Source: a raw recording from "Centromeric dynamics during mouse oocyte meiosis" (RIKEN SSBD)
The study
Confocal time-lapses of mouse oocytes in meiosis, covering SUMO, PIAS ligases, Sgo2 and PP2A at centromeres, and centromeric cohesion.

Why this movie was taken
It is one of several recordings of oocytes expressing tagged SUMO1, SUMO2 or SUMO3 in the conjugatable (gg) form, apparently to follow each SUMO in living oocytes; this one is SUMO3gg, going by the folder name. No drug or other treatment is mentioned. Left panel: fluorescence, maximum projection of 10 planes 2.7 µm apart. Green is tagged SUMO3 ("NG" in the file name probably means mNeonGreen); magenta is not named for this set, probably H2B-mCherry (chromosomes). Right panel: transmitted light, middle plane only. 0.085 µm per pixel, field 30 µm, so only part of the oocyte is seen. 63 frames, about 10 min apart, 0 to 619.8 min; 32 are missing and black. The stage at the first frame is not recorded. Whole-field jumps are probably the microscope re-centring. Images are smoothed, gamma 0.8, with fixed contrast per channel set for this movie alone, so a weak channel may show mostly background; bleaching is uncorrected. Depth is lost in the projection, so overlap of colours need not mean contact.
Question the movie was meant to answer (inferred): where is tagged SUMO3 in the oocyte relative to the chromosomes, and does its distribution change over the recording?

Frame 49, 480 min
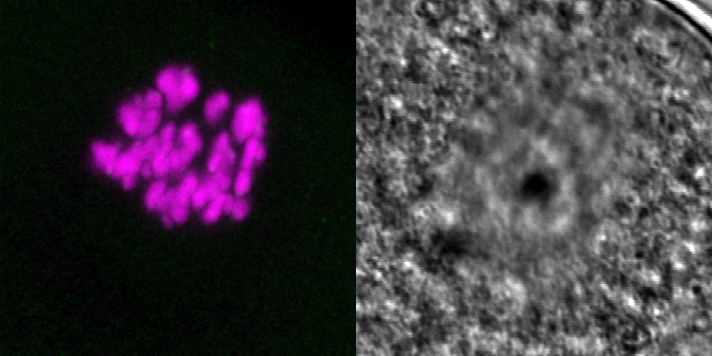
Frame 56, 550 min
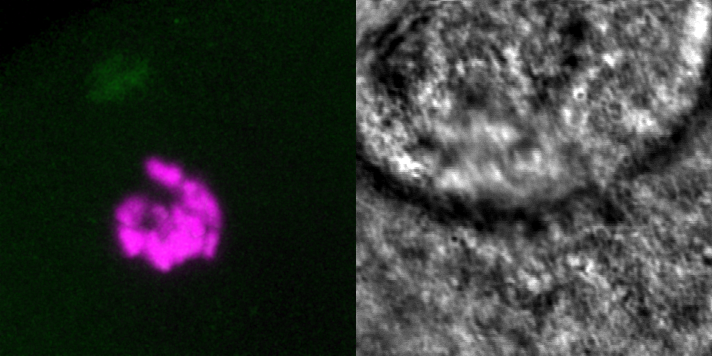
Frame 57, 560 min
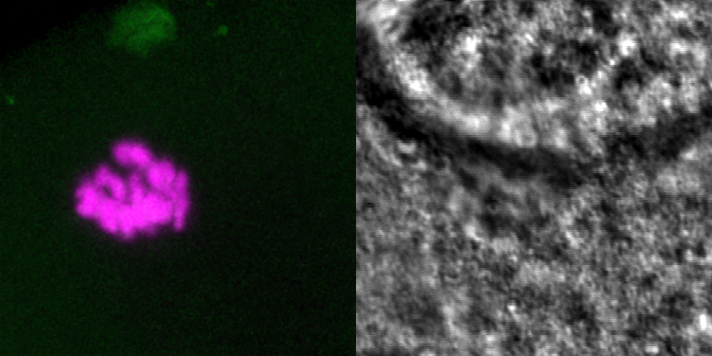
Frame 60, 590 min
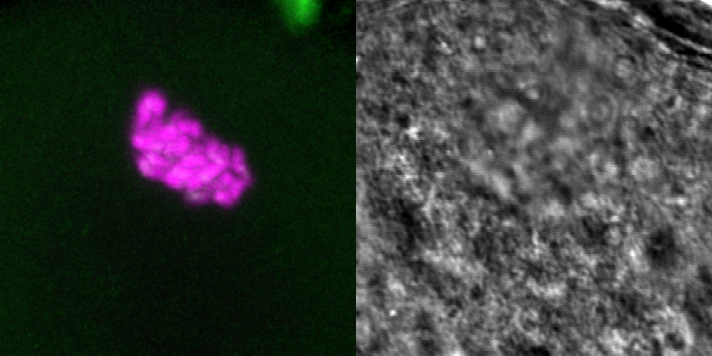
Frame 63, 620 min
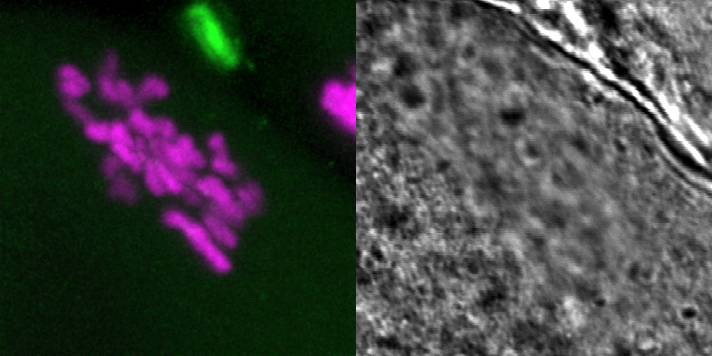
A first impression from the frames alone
Tagged SUMO3 builds up in a chromatin-free structure that becomes a bright bar at the division boundary. Seen: a faint diffuse patch about 5 µm wide at 550-560 min lies 12-14 µm from the chromosomes and has no chromatin signal. By 590-600 min a much brighter patch sits at the oocyte margin, and by 620 min it is a sharp bar about 6-7 by 2 µm along the boundary, with chromatin on both sides. Apart from the chromosomes in the very first frames, it is the strongest SUMO3 structure of the late movie. Inference: SUMO3 or SUMO3-modified proteins may gather on midzone microtubules and compact into the midbody. Against a simple midbody, the early patch overlies the rounded compartment, the bar is offset from the line between the two sets, and the antibody study cited in the notes reported SUMO-2/3 only on anaphase I chromosomes. A SUMO-rich condensate or a tag-driven accumulation remains possible.

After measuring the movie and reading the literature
Tagged SUMO2 and SUMO3 gather where polar body forms
In the three mouse eggs, two with tagged SUMO3 and one with tagged SUMO2, in which the first polar body could be watched pinching off, this small protein modifier built up in a bright disc or bar between the two cells, in the place and with the shape expected of the midbody, though no midbody marker was imaged.

When a mouse oocyte completes meiosis I it pinches off a polar body, and the spindle midzone is squeezed into a midbody between the two cells. The first reader saw tagged SUMO3 gather there. No midbody or microtubule marker, tag-alone or non-conjugatable control exists in what I could open, so place and timing are seen; identity, conjugation and function are not tested.

The object is real. It is found in 6 of 6 main frames from 550 min and in none of the 22 from 60 to 500 min. A striated patch of about 6 x 4 µm, 4.5 times background, becomes a bar of 6.6 x 2.8 µm at 15 times background, with little chromosome signal. Excess signal rises at least six-fold while cytoplasm rises about 1.7-fold.

It recurs in 3 of 3 oocytes that show both telophase cells: two SUMO3, one SUMO2. SUMO3 L21 shows, in one frame, an object 6.9 µm across with a bright core and fainter rim, as a disc seen face-on might. SUMO2 L16 shows it in 8 of 8 frames over about 100 min, first as a ribbon halfway between chromosome sets, then as a bar in the dark gap between the cells. It comes late: sets 26 µm apart in L21 had a flat midzone. Three other movies opened do not reach a testable stage, including the only SUMO1 movie.

I favour the meiotic midbody and its remnant, at about 80%. Several measurements do not help. The bar is 6.6-13 µm off the line between chromosome sets, and its angle to that line is 79 degrees in the main movie but 34-63 in most L16 frames. In L16 the excess signal falls after frame 47, and no bar is in the field in the last three frames. Small round chromatin-free SUMO bodies also appear earlier, in SUMO3 L23 and SUMO1 L2, so a condensate is a live rival. Maximum projection could cause the offset and hides depth; it could not create the object. Published imaging has the mouse midbody staying between egg and polar body into meiosis II (PMC10654508).

SUMO at the midbody of mitotic cells is stated in PMC7390632, the nearest work. In mouse oocytes an antibody study saw SUMO-2/3 only on chromosomes at anaphase I (PMC11496499) and lists no telophase I. The source paper was not available, and may show this. What is left as new is SUMO2/3 at the boundary of a mammalian oocyte in telophase I. Deciding test: SUMO3gg against non-conjugatable SUMO3 with tubulin and MKLP1, plus endogenous SUMO-2/3 staining at telophase I.

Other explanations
1. Tag or over-expressed SUMO2/3 trapped in a dense midbody without conjugation (about 30%): no control opened; cytoplasmic signal rises; antibody study PMC11496499 saw none off chromosomes at anaphase I. Against: 15x over cytoplasm, two paralogues, SUMO reported at mitotic midbodies. 2. SUMO-rich condensate not on the midzone (about 12%): raised after checking, because round chromatin-free SUMO bodies of about 2-3 µm do occur in early meiosis I in SUMO3 L23 f8-10 and SUMO1 L2 f20-29, and L21 has a saturated core. Against: those are small and round, vanish before anaphase, and the late object is a 5-7 µm bar or disc at the boundary. 3. Inclusion or nucleus in the polar body (about 6%): the early patch and the L21 disc overlie the polar-body side. Against: main and L16 objects have no chromatin, and L16's lies in the gap between cells. 4. Display, bleed-through or debris (about 2%).

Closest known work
Nearest, passages read: PMC7390632 states that SUMO accumulates at the midbody in cytokinesis and that KIF4A SUMOylation helps abscission: same place, mitotic human cells. PMC9913629: SUMO2 and PIAS3 have midbody fractions, Aurora B-SUMO does not; mitotic cells. PMC11496499: mouse oocytes, endogenous SUMO-2/3 on chromosomes only at anaphase I; telophase I not listed among its stages. PMC10654508: mouse oocyte midbody with MKLP1 ring and cap, kept between egg and polar body into MII; no SUMO in passages found. PMC6138424: worm oocyte SUMO moves to spindle microtubules by late anaphase. PMC4616058: SENP3, a SUMO-2/3 protease, between separating chromosomes at anaphase I-telophase I in mouse oocytes. PMC6679583: SUMO and central-spindle proteins in worm oocytes. PMC2265688: review; septin SUMOylation in yeast cytokinesis. Left as new: SUMO2/3 at the division boundary of a mammalian oocyte in telophase I, seen live, with its late timing.

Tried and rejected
Bleed-through: rejected for main and L16 (red 5-24 under the object); in L21, red pattern differs from green rim and core. Packing of a fixed amount: not enough for main (>=6-fold rise in excess), although L16 falls after f47; saturation and field edges make late totals lower bounds. Projection: a maximum projection can place an object at another depth onto the boundary and hides relative height, and it could not create the object; it could produce the off-line offset or make a tilted disc look like a patch. The projection also means the L21 'ring and core' may be two things at different depths. Gamma and smoothing affect widths and ratios slightly, fixed contrast hides nothing at 15x. Missing frames: 570-580 min in main, 540-590 min in L21, 530-560 min in L16. Uniqueness of chromatin-free SUMO bodies to telophase: rejected. Persistence to the end in L16: rejected within the field (0 of 3, f58-62). SUMO1: not testable in the one movie opened. All ten searches used.

